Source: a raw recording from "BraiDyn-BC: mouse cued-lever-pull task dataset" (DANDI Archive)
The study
Water-restricted, head-fixed mice learned over 15 sessions to pull a lever with the right forelimb within 1 s of a tone and hold it for a water drop, while calcium activity was imaged across the dorsal cortex.

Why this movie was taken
It is one of many recordings collected to link cortex-wide activity with behaviour during learning; it was not chosen for its content and may be uneventful. Awake female VGluT1-Cre::Ai162 mouse VG1-GC#130, day 15. GCaMP6s in excitatory neurons reports population calcium, not single cells, through the intact skull. Left panel: blue-excited fluorescence. Right panel: change from each pixel's 25th percentile in this clip after violet-reference blood-flow correction (brighter = more active; black -7.3%, white +29.8%); some vessel signal may remain. Olfactory bulbs top, visual cortex bottom, left hemisphere left. Clip 0 to 59.4 s, about 0.3 s per frame (9 raw frames averaged), so faster events are blurred. Tones with successful pulls: 3.8, 24.9, 35.0, 46.2 s; missed tone: 20.6 s; water: 4.7, 25.3, 35.7, 46.5 s. Pulls and licks also occur outside trials, e.g. pulls at 14.1-15.3 and 51.2-54.2 s. No scale recorded.

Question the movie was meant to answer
Does activity across the dorsal cortex change around tones, pulls, licking and water, and if so where and when?

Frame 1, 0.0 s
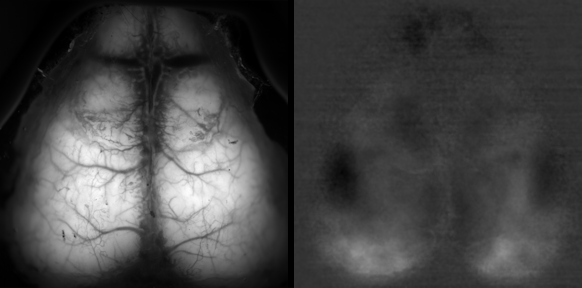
The excitatory neurons of the dorsal cortex are being watched through the intact skull: the olfactory bulbs lie in front, then frontal and motor cortex, somatosensory cortex behind and to the sides, retrosplenial cortex along the midline, and visual cortex at the back. When these neurons spike, calcium enters and GCaMP6s brightens, so each patch sums the calcium of many cell bodies and their processes, and it decays over roughly a second. In a trained mouse, the tone must be turned into a right forelimb pull, which should draw on left motor and forelimb somatosensory cortex. Licking and reward usually recruit both hemispheres. The experiment asks which of these areas change, and when.

The first tone is still 3.8 s away, and the cortex is in an uneven between-trial state. Visual cortex is moderately active on both sides, while lateral somatosensory cortex, probably around the whisker area, sits below its own reference level, more deeply on the left. Motor and frontal cortex stay near reference, with no sign of a pull-related response. The mirrored pattern suggests a shared brain state, perhaps quiet waiting with little whisking, though incompletely corrected blood flow could contribute to the lateral dips. One frame cannot say whether visual activity is rising or falling.

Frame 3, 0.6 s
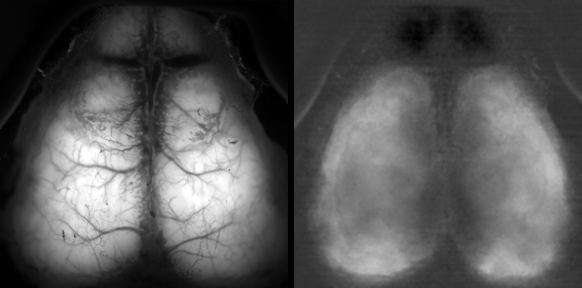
Excitatory neurons across most of the dorsal cortex become active together within about 0.6 s, more than 3 s before the first tone and with no pull listed here. The lick sensor records contacts from 0.2 to 0.8 s, so the rise comes with an uncued lick bout. By 0.3 s frontal, motor and somatosensory cortex have climbed above reference on both sides. By 0.6 s they are higher still (frontal about +14%), strongest in anterolateral cortex and along the lateral margins. The somatosensory patches that were depressed have already recovered, and visual cortex, high from the start, also rises. Retrosplenial and medial frontal cortex lag, so this is broad recruitment with a regional pattern. The unprocessed fluorescence brightens by a similar fraction, so the rise is mostly calcium.

The speed, symmetry and timing fit licking and the arousal and whisking that probably go with it, rather than a right-forelimb command, which should favour left motor cortex. Vessel outlines briefly appear at 0.3 s, so slight motion or residual blood signal may contribute. The olfactory bulbs fall below reference, perhaps from reduced input or imperfect blood correction.

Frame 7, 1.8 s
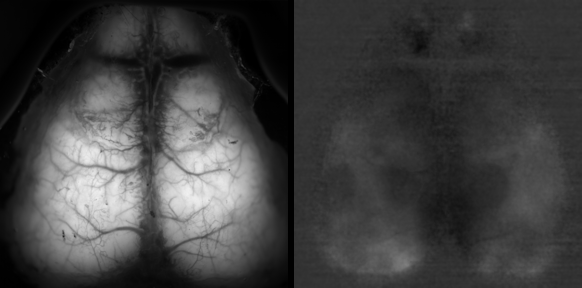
The cortex-wide burst peaks near 0.9 s, then subsides as the lick bout ends at 0.8 s, well before the first tone. This fits a brief movement episode with arousal better than a cued response. Most dorsal cortex returns close to reference by 1.8 s, and unprocessed fluorescence dims too. A fall over about 0.9 s is compatible with spiking dropping while GCaMP6s decays.

The regions do not switch off together. Frontal and motor cortex lose most of their signal by 1.5 s, while somatosensory cortex, probably including limb and whisker areas, and visual cortex stay raised longer. The last weak activity is in right lateral somatosensory and left medial visual cortex; this lag could reflect sensory feedback from the licking or from whisking along with it. Retrosplenial cortex and the adjacent medial parietal region dip below reference, through reduced firing or imperfectly corrected delayed blood inflow.

The olfactory bulb dip largely reverses by 0.9 s and the signal keeps fluctuating, so it is weak evidence for reduced input.

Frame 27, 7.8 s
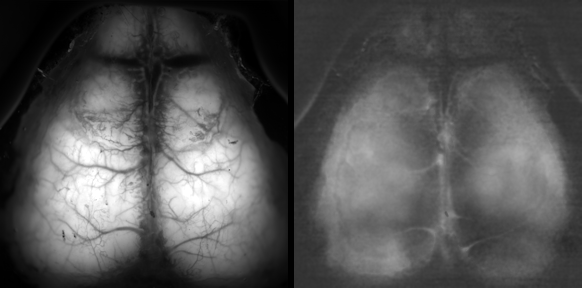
The cortex passes through a quiet pre-tone state, then becomes broadly active as the mouse pulls and licks for the reward. After a shallow trough at 2.1 s, excitatory neurons in medial frontal/secondary motor and retrosplenial cortex rise on both sides at 2.7-3.0 s, to about +10% and +6%, while paired posterior somatosensory/parietal patches fall below reference and keep sinking. No lick or pull is recorded and body movement is among the lowest of the clip, so this opposed midline-lateral pattern probably belongs to quiet waiting. By 3.9 s, about 0.1 s after the tone, the midline signal has largely faded and most cortex is low, too early to expect much cue-evoked GCaMP6s signal.

Frontal and lateral cortex are still low at 4.5 s and rise from 4.8 s, with pull and water at 4.7 s and licks from 4.8 s; activity is widespread by 5.7 s. The rise is bilateral, but a compact left focus, probably forelimb sensorimotor cortex, stands out at 5.7-7.2 s during and after the pull (4.7-6.6 s). At 6.6-6.9 s activity concentrates in somatosensory cortex, then broadens at 7.8 s as a new pull starts (7.7 s), including left visual cortex. Bright midline vessels warn of residual vessel signal then.

The olfactory bulbs are deeply low from 2.7 to 5.4 s and recover by 6.0 s, about a second after cortex activates, so they may follow state or breathing.

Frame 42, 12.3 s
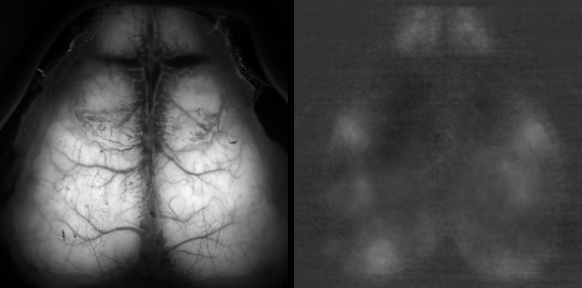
The cortex stays engaged while the mouse keeps licking and pulling, then winds down in stages. Widespread bilateral activity persists at 8.4 s, with pulls listed at 7.7-10.4 s and licks to 10.4 s, and a right forelimb-region focus even exceeds the left at 8.7-9.3 s, although the right limb works the lever. Frontal and motor signal fades by 10.2 s. Somatosensory cortex outlasts it, including a medial posterior patch, probably trunk/hindlimb or adjoining parietal cortex, that strengthens on the left by 10.8 s. The left forelimb region rises again to about +12% at 11.1-11.4 s, alongside a further pull (11.1-11.7 s), so neurons kept firing with continued movement rather than GCaMP6s merely decaying. By 12.3 s, after that pull ends, most of this activity has collapsed, leaving paired anterolateral somatosensory patches and visual foci, strongest on the left, while left motor cortex dips below reference. The midline vessel signal fades by 10.2 s, so the later somatosensory pattern is less suspect as contamination.

The olfactory bulbs rise from 8.4 s and stay raised to 12.3 s as cortex quiets, so they trail cortex rather than tracking it instant by instant; sniffing that accompanies movement could drive them.

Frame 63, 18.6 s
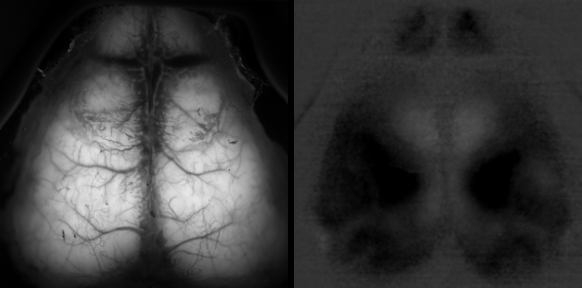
The cortex activates broadly around the uncued pulls at 14.1-15.3 s and licks at 14.0-14.9 s, so neither tone nor reward is needed for this recruitment. Visual cortex leads: its left side is already raised as the interval begins, and both sides are up by 13.2 s. By 14.4 s frontal, motor and somatosensory cortex are active on both sides. A compact left focus, probably forelimb sensorimotor cortex, brightens to 15.0 s and persists at 15.6 s, at the site seen during the first trial's pull, and plausibly reflects right-forelimb movement and feedback. Right forelimb and lateral somatosensory cortex are as bright overall, so licking, whisking or posture probably contributes. Bright vessels at 14.4 s mean some midline signal is blood or motion.

Activity collapses by 16.5 s, leaving a right lateral somatosensory patch that is gone by 17.4 s. A brief pull listed at 16.9 s falls in this trough and recruits no region above reference, so lever movement alone need not raise cortex. By 18.6 s medial frontal/secondary motor cortex sits slightly above reference while paired posterior somatosensory/parietal areas fall deeply below it. This repeats the pre-tone pattern, suggesting a recurring quiet state. The dips are present in unprocessed fluorescence, and the inferred violet signal is not lowered as blood inflow would require, so reduced firing is likelier.

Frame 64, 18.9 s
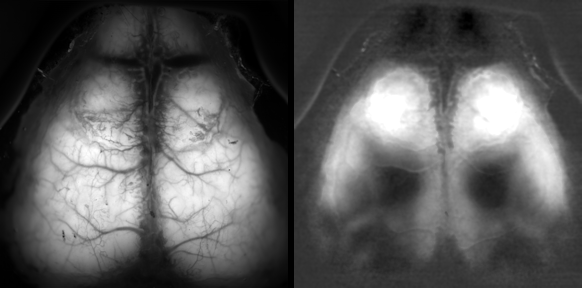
Excitatory neurons in frontal and motor cortex fire in a sudden, near-synchronous burst on both sides. Within one 0.3 s step the GCaMP6s signal goes from just below reference to the top of the display range, about +30%, the largest single step yet. The lateral margins, probably mouth and whisker somatosensory cortex, rise strongly too, while retrosplenial cortex rises moderately. The paired posterior somatosensory/parietal patches recover much of their dip but stay slightly below reference, and visual cortex barely joins.

This comes 1.7 s before the next tone, so the tone cannot have caused it. Lick contacts start at 19.0 s, inside this frame, so frontal firing begins with, or just before, licking; that and the symmetry argue against a purely right-forelimb command. But earlier lick bouts raised frontal cortex only to about +14% or less. Abnormally synchronous discharges remain possible: in some GCaMP6 lines they are brief, exceed 10% in widefield imaging and are typically absent from visual cortex [PMC5604087], though this genotype was not among those tested there. Faint vessel and skull outlines suggest slight motion, but the unprocessed frontal fluorescence brightens by about 32%, so almost all of the rise is calcium.

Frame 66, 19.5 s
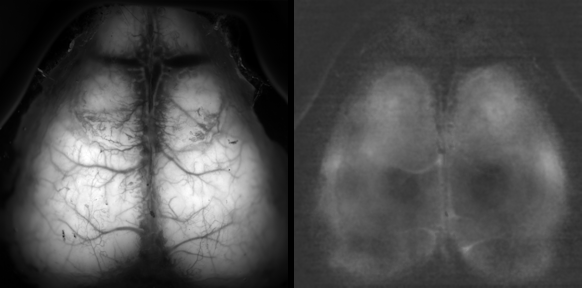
The frontal and motor burst fades over about 0.6 s. Excitatory neurons there keep roughly two thirds of their signal at 19.2 s and about a third at 19.5 s, still 1.1 s before the tone. This half-decay of about 0.4 s is close to that of GCaMP6s in cortical neurons (0.36-0.65 s in one transgenic line [PMC4177405]), so firing probably stopped almost at once on both sides, leaving the indicator to decay. Licks are recorded from 19.0 to 19.5 s, so frontal firing was concentrated at the start of the bout and did not last through it. That fits a lick-initiation burst or an abnormal synchronous discharge that set off a brief mouth movement; without an electrical recording these cannot be separated.

Activity also evens out from front to back. The paired posterior somatosensory/parietal patches climb to just above reference and visual cortex rises slightly, while retrosplenial cortex declines. Lateral somatosensory cortex, probably mouth or whisker areas, holds a focus longest on the right, perhaps from sensory feedback. The olfactory bulb dip disappears. Midline and bridging vessels brighten at 19.2 s, so residual blood signal or slight motion contaminates the medial areas.

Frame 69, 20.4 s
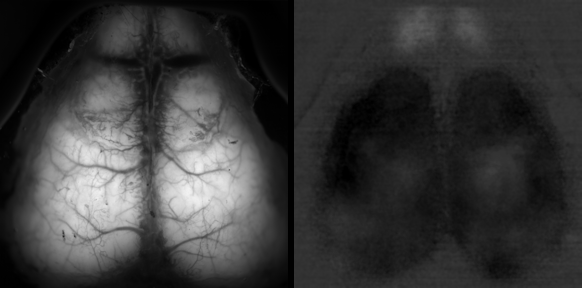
The dorsal cortex falls into a trough after the frontal burst and lick bout, all before the 20.6 s tone, so the coming missed cue meets a quiet cortex. Activity first moves backward: by 19.8 s frontal and motor signal has faded while a left focus, probably forelimb somatosensory, and posterolateral visual cortex on both sides are raised. By 20.1 s frontal and anterolateral cortex drop below reference, and by 20.4 s most cortex is below it, deepest in left anterolateral areas. The paired posterior somatosensory/parietal patches, lowest at 18.6 s, now stay near reference, reversing that pattern.

Post-burst inhibition or reduced excitatory drive could silence frontal neurons, but delayed blood inflow 1-2 s after the burst could deepen the dip if undercorrected. Low cortex alone need not explain the miss, since it was also mostly low at 3.9 s, before a successful pull.

The olfactory bulbs rise as cortex falls, peaking near 20.1 s, about a second after the burst, again trailing cortex; a change in sniffing with the lick bout could explain this.

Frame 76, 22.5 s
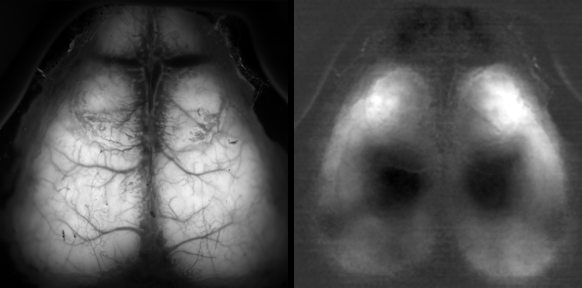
The missed tone at 20.6 s finds the cortex still falling, and no frontal-motor response develops within the 1 s allowed for a pull. Frontal, motor and somatosensory cortex sink further to 21.0 s, deepest on the left, about 2 s after the burst, so delayed blood inflow may add to reduced firing. Visual cortex escapes this trough and rises on both sides to 21.6-21.9 s. Because the rise begins almost with the tone, it more likely reflects an ongoing state change than a cue response.

Frontal cortex only nears reference by 21.6 s, while the paired posterior somatosensory/parietal dips return. Then, between 22.2 and 22.5 s, anterolateral frontal/motor and lateral somatosensory neurons fire together on both sides. This late burst resembles the one at 18.9 s in its map and in the preceding posterior dips, which now persist. But no lick or pull is recorded, and body movement over 22-24 s is among the lowest of the clip. That favours an internally generated synchronous event, possibly an abnormal discharge, over a movement command, though whisking or a mouth movement that misses the sensor is not excluded. The unprocessed frontal fluorescence rises by about 20%, so this is calcium. The olfactory bulbs fall again before it.

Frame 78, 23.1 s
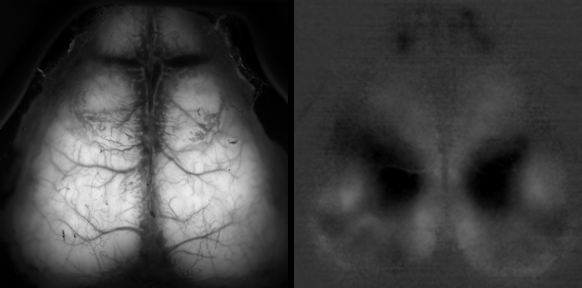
The second frontal burst switches off even more abruptly than the first. Anterolateral frontal and motor neurons lose well over half their signal by 22.8 s and sit only slightly above reference by 23.1 s, still 1.8 s before the next tone. This rapid collapse on both sides implies a very brief synchronous event. No lick or pull is recorded here, so an abnormal discharge or an unrecorded twitch fits better than a lick bout.

Activity then passes backward, as after the first burst. Retrosplenial and medial visual cortex rise as frontal signal falls at 22.8 s, then fade, leaving paired lateral foci at 23.1 s, probably posterior whisker somatosensory or neighbouring auditory cortex. These could reflect sensory feedback or spread through corticocortical connections.

Unlike after the first burst, the paired posterior somatosensory/parietal dips deepen and extend anterolaterally, so the two aftermaths are not identical. The dips preceded this burst, so its own delayed blood inflow cannot have started them; reduced firing is plausible, though the vessel crossing the left dip shows correction is imperfect.

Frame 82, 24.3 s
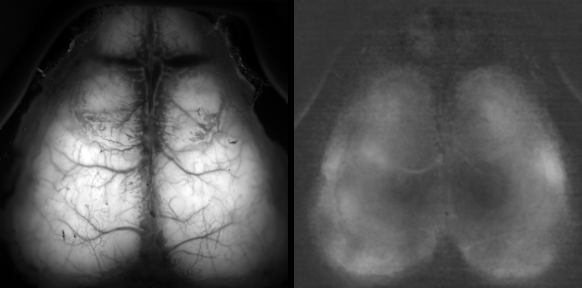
The cortex drops into a second trough and then switches on broadly with an uncued lick bout (23.8-24.2 s), all before the 24.9 s tone. By 23.4 s frontal and visual activity fades while the paired dips deepen and spread into anterolateral somatosensory cortex. The unprocessed fluorescence is low there too, and the inferred violet signal is raised rather than lowered, so reduced firing explains the dips better than delayed blood inflow, though the correction may exaggerate them. From 23.7 to 24.0 s excitatory neurons in frontal, motor, lateral somatosensory and visual cortex then rise on both sides. By 24.3 s this is sustained, unlike the two brief bursts, and reaches only about +9% frontally, which fits licking with arousal.

The lateral margins, probably mouth or whisker areas, are strongest, and a compact left focus, probably forelimb sensorimotor cortex, appears by 24.3 s. No pull is listed, so a forelimb or posture adjustment could drive it, but it cannot be a response to the coming cue. Midline and bridging vessels brighten at 23.7-24.0 s, hinting at motion or blood change, yet cortical activity persists as they fade. The posterior dips largely fill in, and the olfactory bulbs climb back to reference slightly after the cortex.

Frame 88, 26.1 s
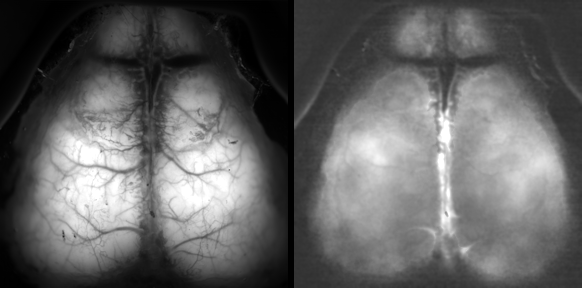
The successful trial engages sensorimotor cortex around the pull, with a left bias, then broad cortex once licking starts. The left focus, probably forelimb sensorimotor cortex, was already active before the 24.9 s tone. It strengthens to 25.2-25.5 s, reaching about +20% against +9% on the right, as frontal and anterolateral cortex fall to or below reference. The lever movement is listed from 25.3 s, so this fits preparation, right-forelimb movement and its sensory feedback better than a general rise in arousal. A weaker right somatosensory patch suggests that posture or the other limbs also contribute. A left posterolateral focus, probably whisker cortex, peaks near 24.9 s but starts before the tone, so it is not a cue response.

Frontal, motor and lateral somatosensory neurons stay unrecruited when water arrives (25.3 s). They brighten on both sides from 25.8 s and further by 26.1 s, as licks begin (25.9 s), so the broad rise follows licking and its arousal more closely than the water itself. The midline venous sinus brightens too, as after the first reward, so motion or uncorrected blood makes the medial signal unreliable.

The olfactory bulbs rise from 24.6 s and stay raised while frontal cortex first falls and then recovers, perhaps because of sniffing.

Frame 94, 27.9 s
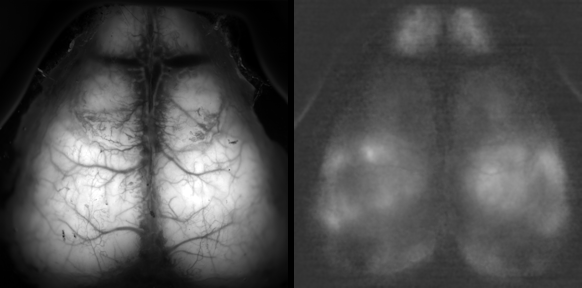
The rewarded response peaks at 26.4-26.7 s, just over 1 s after water, then contracts onto somatosensory cortex, repeating the staged wind-down of the first rewarded trial. Excitatory neurons brighten on both sides, most strongly in the left focus, probably forelimb sensorimotor cortex (about +29%). A new lever pull is listed from 26.5 s and body movement is the highest of the clip, so renewed pulling and posture could sustain that focus, with licking (from 25.9 s) and arousal behind the broader activity. Frontal and motor signal then fades towards reference by 27.6 s although licking and pulling continue, so frontal firing is strongest at the start of the bout.

By 27.9 s a compact remnant of the left focus, a right medial patch (probably hindlimb/trunk) and paired lateral bands persist around dimmer areas, probably whisker cortex. Ongoing limb, postural and orofacial feedback probably holds them up, though slower decay from a higher peak also contributes.

The midline venous signal vanishes between 26.4 and 26.7 s while cortex stays bright, so it probably reflects motion more than slow blood flow and does not explain the broad rise. The olfactory bulbs stay raised as frontal cortex quiets.

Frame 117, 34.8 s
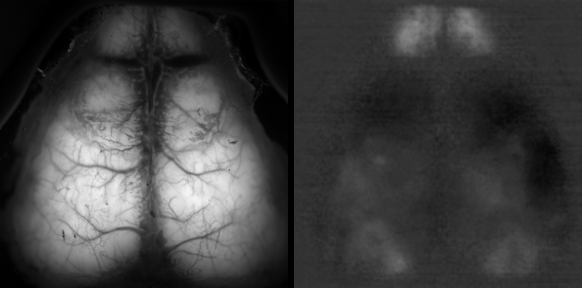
Somatosensory cortex does not simply wind down from the reward: its excitatory neurons fire again while pulling and licking continue (to 30.5 and 30.8 s). Paired medial patches, probably hindlimb/trunk, narrow by 29.1 s and then strengthen at 30.3 s, more on the right, while medial frontal cortex stays near reference. The left focus, probably forelimb sensorimotor cortex, flares at 30.9-31.5 s, around a further brief pull (31.4 s), though the right side is similarly bright. Slow GCaMP6s decay cannot explain this rebound; body movement is high here, so limb and postural movement with sensory feedback is likelier.

Visual cortex behaves separately, dipping at 29.1 s and rising on both sides by 31.2 s as the somatosensory patches peak. By 32.4 s, with the lever and spout quiet, the patches have faded and frontal cortex has dipped. A weak broad recovery at 33.6 s, beside a short lick bout (33.4-33.6 s), gives way by 34.8 s to a trough, deepest in right anterolateral cortex, with visual cortex slightly raised. The 35.0 s tone will therefore meet another quiet cortex, so low activity before a cue is not special to the missed one.

The olfactory bulbs fade at 30.3 s, recover by 31.2 s and are highest at 31.5-32.4 s, just after the somatosensory peak.

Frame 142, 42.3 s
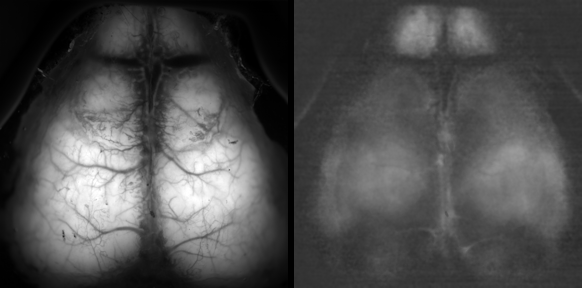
The rewarded trial lifts the cortex out of its trough, and somatosensory cortex then stays engaged for more than 6 s after water while the mouse keeps pulling (36.2-39.6, 40.0-42.2 s) and licking. The cortex is still below reference at 35.1-35.4 s, just after the tone. By 35.7 s, with licks from 35.5 s, the pull at 35.6 s and water at 35.7 s, excitatory neurons in limb and lateral somatosensory cortex start to rise on both sides, more strongly on the right by 36.0 s. The left-biased response of the 24.9 s trial is therefore not evident, even around this pull.

By 36.6-37.2 s activity includes frontal, lateral and visual cortex, consistent with licking, pulling and arousal. Medial frontal signal fades by 38.4 s, but paired somatosensory patches, probably forelimb to hindlimb/trunk, persist and strengthen again at 42.3 s. Firing driven by the continued limb, postural and orofacial movement probably sustains this, so reward is not always followed by a steady wind-down.

Visual cortex dips at 38.4 and 41.1 s and partly recovers after each, showing that somatosensory engagement is not uniform arousal. Reduced drive or undercorrected blood could cause the dips; midline and bridging vessels brighten at 37.2 and 41.1-42.3 s.

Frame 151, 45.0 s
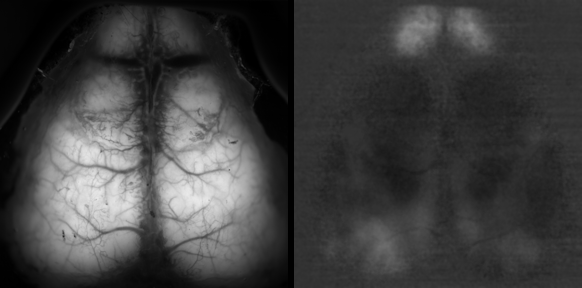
Somatosensory cortex makes one last surge about 7 s after water, then the whole cortex shuts down before the 46.2 s tone. Excitatory neurons in the paired medial patches, probably hindlimb/trunk, and in the right forelimb region brighten to 42.6-43.5 s while visual cortex sinks. The last pull ended at 42.2 s but licking continues to 43.6 s, so orofacial, postural or limb-release movement and its feedback is the likely drive.

At 43.8 s, as licking ends, the activity spreads out: the patches dim as visual cortex rises on both sides. Frontal and motor signal is largely gone by 44.4 s. At 45.0 s only visual cortex stays clearly raised, mostly on the left, much as visual cortex escaped the trough just after the missed tone. Body movement is low by now.

The deepest dips now lie where the medial patches peaked about 2 s earlier. Firing may be suppressed there after strong activity, but locally delayed, undercorrected blood inflow fits equally well, since the inferred violet signal falls there. The midline vessel signal weakens by 43.8 s while cortex stays active. The olfactory bulbs remain raised throughout, outlasting the cortical shutdown.

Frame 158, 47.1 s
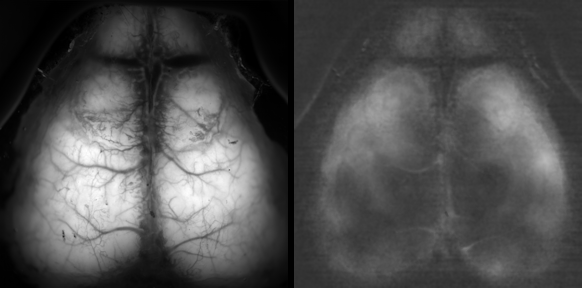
The cortex reaches a deep trough as the 46.2 s tone arrives, then sensorimotor cortex switches on around the successful pull and the licking. Retrosplenial cortex rises briefly at 45.3 s while the paired posterior somatosensory/parietal dips deepen. By 46.2 s visual cortex has also sunk, unlike after the missed tone, but frontal cortex is already recovering.

At 46.5 s, as licks (46.4 s), pull and water (both 46.5 s) begin together, excitatory neurons in left motor cortex and a left band, probably forelimb somatosensory, rise slightly ahead of the right side, by only 1-2%. This left lead fits the right-forelimb pull, though the tone may contribute. By 47.1 s anterolateral frontal/motor and lateral somatosensory cortex are active on both sides, strongest on the right, consistent with licking and arousal. Midline and bridging vessels brighten from 46.5 s, so motion probably contaminates medial areas.

The dips largely fill within about 0.9 s, which favours reduced firing over slow blood inflow alone. The olfactory bulbs stay raised through the trough and dim slightly as cortex activates.

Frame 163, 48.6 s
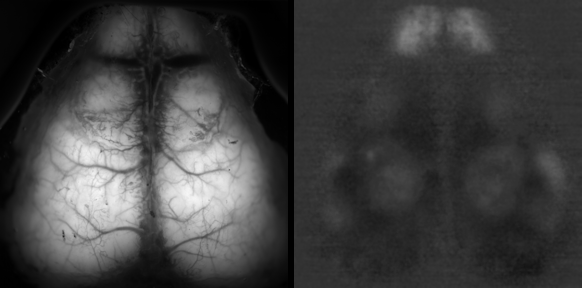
The frontal part of the rewarded response ends early again: frontal and motor neurons shut down within about 1.5 s of water, although the pull and the licking continue to 48.8-48.9 s. Frontal firing therefore goes with the start of the bout more than with its upkeep; only the first reward held frontal activity for several seconds. Activity first spreads back into visual cortex on both sides at 47.4 s while anterolateral frontal signal is already falling. By 48.0 s most of both has faded, at a rate compatible with firing dropping and GCaMP6s decaying. By 48.6 s medial frontal/secondary motor and visual cortex lie below reference.

Somatosensory cortex is weaker than after the other rewards but outlasts the motor areas. A right lateral focus, probably whisker or mouth cortex, and paired medial patches, probably hindlimb/trunk or adjoining parietal cortex, stay weakly raised. Lever holding and licking could supply their feedback, although the patches stand out mainly because their surroundings fall. Midline vessel signal has largely gone by 48.0 s.

The olfactory bulbs brighten from 47.4 s, just after the frontal peak, then stay high; sniffing around the reward is a plausible drive.

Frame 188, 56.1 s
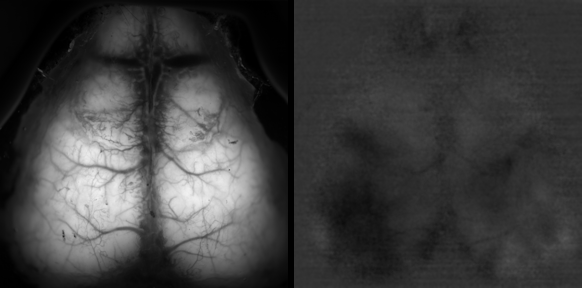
The cortex is recruited around the uncued pulls (51.2-54.2 s) and licks (51.2-54.1 s), again without tone or water, then falls into a trough. At 49.2-49.8 s, after the previous pull has ended and well before these, excitatory neurons in the left focus, probably forelimb sensorimotor cortex, and the paired medial patches are already active. Body movement is high then, so an unlisted limb or posture adjustment is likely, and the focus is not a specific marker of pulling.

Anterolateral cortex dips on both sides at 50.4-51.0 s, in a still moment just before the pulls, while the medial patches persist. At 51.3 s, as pulling and licking start, neurons across frontal, medial frontal, retrosplenial, somatosensory and visual cortex rise together by about 4-6%, and midline vessels brighten briefly. By 52.2 s medial frontal and retrosplenial cortex have fallen below reference, while lateral frontal/motor and somatosensory cortex stay active to 54.3 s, with right and left forelimb foci similar at 53.7 s, so licking, bracing or whisking probably contributes. The broad onset followed by a lateral sustained pattern shows that beginning and continuing the movements engage different areas.

Activity fades by 54.9 s, after the movements stop. At 56.1 s left posterolateral cortex is deepest, through reduced firing or undercorrected blood, and the olfactory bulbs have dropped too.

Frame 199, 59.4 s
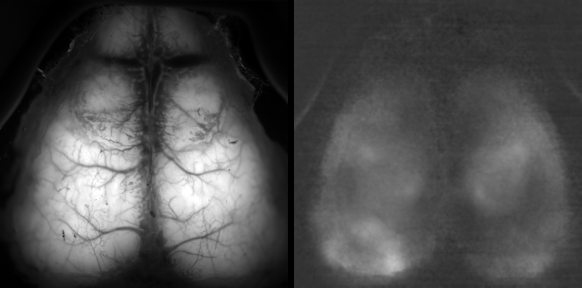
The cortex passes through two more uncued cycles, with no tone or water but with short pulls and licks in each (56.6-57.0 and 58.7-59.1 s). Visual foci appear on both sides at 56.4 s, just before the first. At 56.7 s, as pull and licks begin, excitatory neurons in frontal/motor, lateral somatosensory and retrosplenial cortex are active on both sides, more than the paired posterior areas between them. By 57.0-57.3 s the right forelimb region is brighter than the left, although the right limb moves the lever, so posture, bracing or the other limb probably contributes. Activity then shifts backward: by 57.6 s frontal signal has faded and visual cortex is raised. This repeats the aftermath of the earlier bursts, though weaker.

At 58.2 s somatosensory cortex falls deeply on both sides while left visual cortex brightens. The dips largely fill within 0.6 s, as the second pull and licks start, favouring reduced firing, though undercorrected blood may add. Left visual cortex stays raised to 59.4 s, so its neurons probably keep firing. Right-eye input or an internal state could explain the asymmetry.

By 59.4 s limb and lateral somatosensory cortex are active on both sides, just after that second bout. The olfactory bulbs brighten only briefly, near 57.6-57.9 s, about a second after the first activation. Such uncued cycles mean that broad activation alone cannot identify a task response, but they do follow movement.

